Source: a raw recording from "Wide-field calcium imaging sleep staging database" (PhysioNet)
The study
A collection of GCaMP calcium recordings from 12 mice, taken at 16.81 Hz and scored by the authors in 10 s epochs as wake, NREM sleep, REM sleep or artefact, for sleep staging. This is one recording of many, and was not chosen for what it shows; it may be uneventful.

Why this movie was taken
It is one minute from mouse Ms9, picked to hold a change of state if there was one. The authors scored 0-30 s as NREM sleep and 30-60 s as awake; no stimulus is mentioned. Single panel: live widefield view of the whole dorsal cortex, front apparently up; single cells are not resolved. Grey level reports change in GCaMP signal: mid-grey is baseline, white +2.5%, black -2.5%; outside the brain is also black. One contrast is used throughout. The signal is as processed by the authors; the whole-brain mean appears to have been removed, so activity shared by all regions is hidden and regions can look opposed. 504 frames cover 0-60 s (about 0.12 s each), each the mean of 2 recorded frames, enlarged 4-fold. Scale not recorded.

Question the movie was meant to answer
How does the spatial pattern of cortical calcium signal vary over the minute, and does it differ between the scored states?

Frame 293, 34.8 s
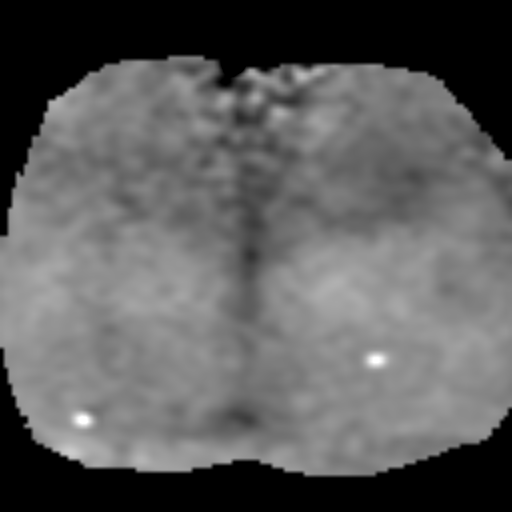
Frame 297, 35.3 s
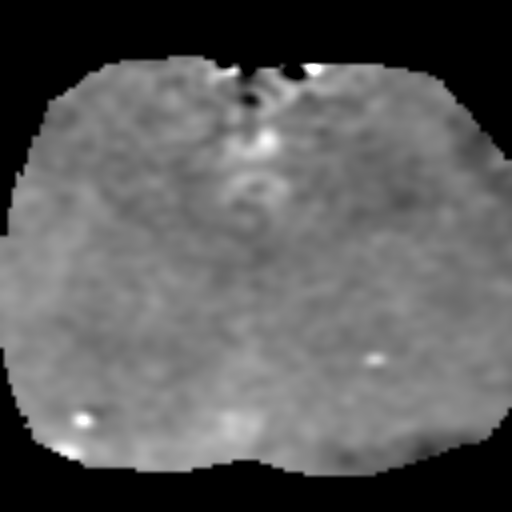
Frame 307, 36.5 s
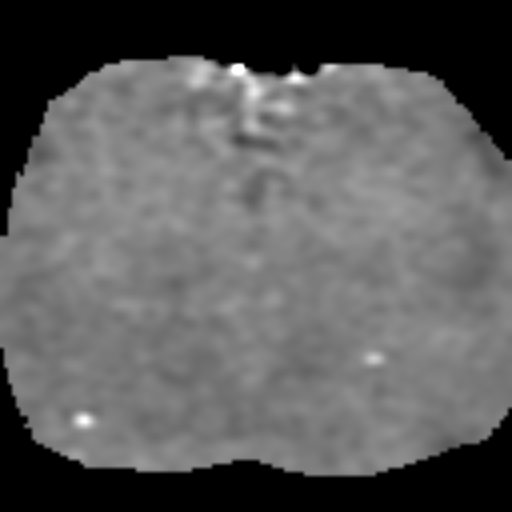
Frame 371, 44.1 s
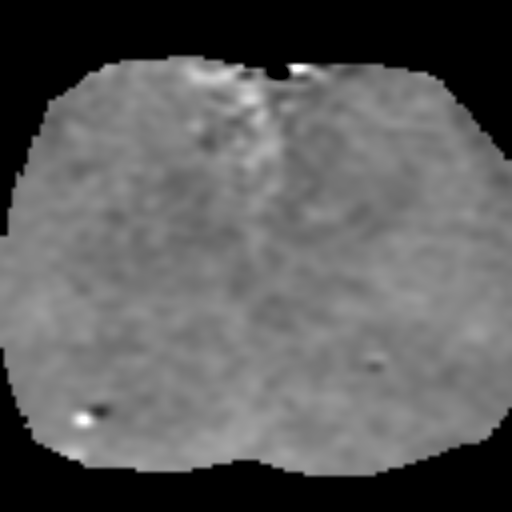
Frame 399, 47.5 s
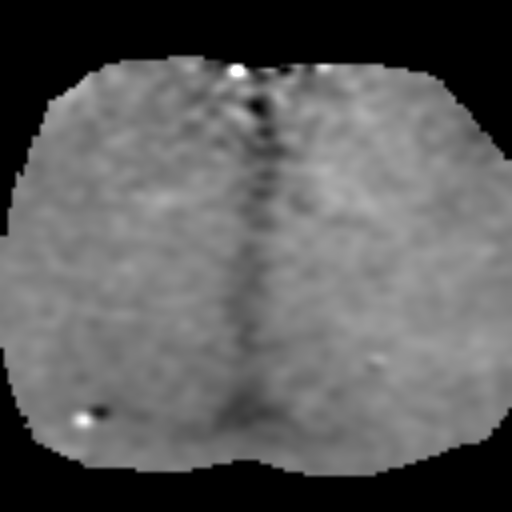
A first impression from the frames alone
Large midline veins and somatosensory cortex change in opposite directions from frame to frame in scored wake, hardly at all in scored NREM. Seen: the sinus and confluence fall while somatosensory cortex rises at 34.8, 35.4, 42.9, 43.5, 48.6 and 50.5-50.7 s, often returning within one or two frames. My summary puts the correlation at about -0.5 to -0.7 in wake epochs and near 0 in NREM, apart from single events such as 6.7 s. Known: even the fastest transgenic GCaMP6 line usually decays more slowly than this (PMC4177405). Inference: mean removal turns a shared rise, light change or movement into opposition between neuron-poor vein and cortex. This is the clearest difference between the two scored halves, and a classifier trained on such data could be reading movement or venous pulsation instead of cortical state. A second recording of this mouse showed it in wake and a third did not, so it is not a fixed sign of wake.

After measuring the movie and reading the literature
Midline vein dims while cortex brightens, without cause shown
In two of four recordings of one mouse, the large midline vein dims for a fraction of a second while cortex on both sides appears to brighten; in wake this coincides with sudden changes at the rim of the image, so movement or image processing is likelier than a marker of being awake, but neither is proved.

The observation is there. In this minute of mouse Ms9 the sagittal sinus and its confluence dim for one or a few frames while somatosensory cortex on both sides brightens. Frame-to-frame correlation is -0.69, -0.63, -0.56 in the wake epochs and -0.20, -0.05, -0.05 in NREM. Across six movies an automatic rule finds 15 dips, 11 in wake and 4 in NREM, in three movies: two of Ms9 and one of Ms8; cortex is above its local median at all 15.

It does not mark wake. Fast opposition beyond chance occurs in 4 of 17 wake epochs, all Ms9. Without differencing, states do not separate in the other Ms9 recordings, and REM reaches -0.68. Ten of 251 steps carry 65% of the wake covariance. The confluence opposes cortex in NREM also (-0.22 to -0.55), and far-lateral cortex opposes the sinus more than somatosensory cortex does, so 'somatosensory' is too narrow.

The cause is not shown. All 11 wake dips accompany a burst of change at the rim of the field. This suggests movement, but the proxy is imperfect: with the lateral rim alone 5 of 11 qualify, none of 4 NREM dips qualifies, and 36 of 47 bursts have no dip, including all 15 in Ms10, whose midline is poorly visible. I put movement-linked venous or optical change at about 50%.

Mean removal remains a serious contributor. The whole-brain mean is gone. A uniform subtraction cannot create the trough of the sinus relative to its flanks, but it can create the opposite rise of cortex. My first local-difference test seemed to exclude this; its reference lay in the venous halo. Cleaner references leave -0.54, -0.48, -0.10 or -0.38, -0.25, +0.21 in the three wake epochs, so it is not excluded. Real cortical activation is also open: GCaMP6f with a half-decay of 140 +/- 70 ms (PMC4177405) can return within two frames, so the first reader's kinetic argument is weak. Sideways shift is unlikely from the single central trough; heartbeat would be aliased and is untested.

The nearest paper opened, PMC12119086, shows movement- and vessel-linked changes in activity-independent GFP. PMC5648115 regresses the global signal to remove motion and pulsation. What is left as new is a small case in this dataset. The source paper was not found, and the idea that a sleep classifier reads these events is untested. A quality-control caution, not a finding about sleep.

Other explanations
(1) Mean removal makes or enlarges the cortical rise: about 50%, compatible with the best explanation for the vein. Test: local differences, in which a uniform subtraction cancels. My first version gave -0.70, -0.78, -0.67 in wake and -0.40, -0.43, -0.37 in NREM, but its posterior reference lay in the venous halo. With cleaner references the main-movie wake values are -0.54, -0.48, -0.10 (visual) and -0.38, -0.25, +0.21 (far lateral), NREM -0.13 to 0.05; Ms9_fc4 wake -0.38 and -0.20. So two or so wake epochs keep some opposition and the third does not: mean removal is not excluded, and I withdraw the claim that it fails. The sinus trough relative to its own flanks survives uniform subtraction. (2) Mean removal alone, vein passive and GCaMP-poor, with real broad cortical activation: about 25%. PMC4177405 gives GP5.17 half-decay 140 +/- 70 ms, so a return in two frames (0.24 s) is compatible; one-frame sinus reversals (f408-f409, f424-f425) fit less well. (3) Sideways shift: about 10%; no side lobes, which does not test height or focus. (4) Regular pulsation: no narrow sinus peak above 0.5 Hz in main, where power is highest at 0.5-0.7 Hz; heartbeat would alias at 8.4 Hz, so untested. (5) Fixed sign of wake: rejected, 13 of 17 wake epochs lack it. Rivals overlap; figures need not sum to one.

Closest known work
Nearest opened: PMC12119086 (passages). Activity-independent GFP in mouse cortex rises about 1% at locomotion onset, related to vessel calibre; the authors suspect the superior sagittal sinus contributes to occlusion over ACC. Same: movement- and vessel-linked apparent fluorescence of similar size. Differs: mainly two-photon, GFP control, no sleep scoring; the passages read do not show sub-second sinus dips. Left as new: only sub-second sinus dips with broad bilateral brightening in this processed data, 15 events in 3 of 6 movies, cause unproved. PMC5648115 (opened, passages): Washington University GCaMP imaging; ratiometric haemoglobin correction and global-signal regression to remove motion and cardiac pulsation; sinus events not seen in those passages. PMC11209646 (opened, passages): effect of global removal is spatially varying; voltage imaging. PMC4177405 (opened): kinetics. PMC13563530 (opened): not relevant.

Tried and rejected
Could raw-data handling have made it? Yes for the cortical rise: mean removal can do so, and pixelwise regression would not cancel in local differences. Averaging two recorded frames blurs and aliases fast pulsation. Fourfold enlargement and 8-bit contrast do not explain the event: no clipping at six events, no paired repeats. The minute was picked for a state change and holds one. Vessel-scale high-frequency energy as motion index: not informative. Local-difference test with a venous reference: withdrawn after a check. Whole-rim movement proxy: weakened by the lateral-rim version and by 36 of 47 bursts without a dip. Wake as sufficient cause: rejected. Not runnable: mean restoration, reflectance, movement record, classifier.

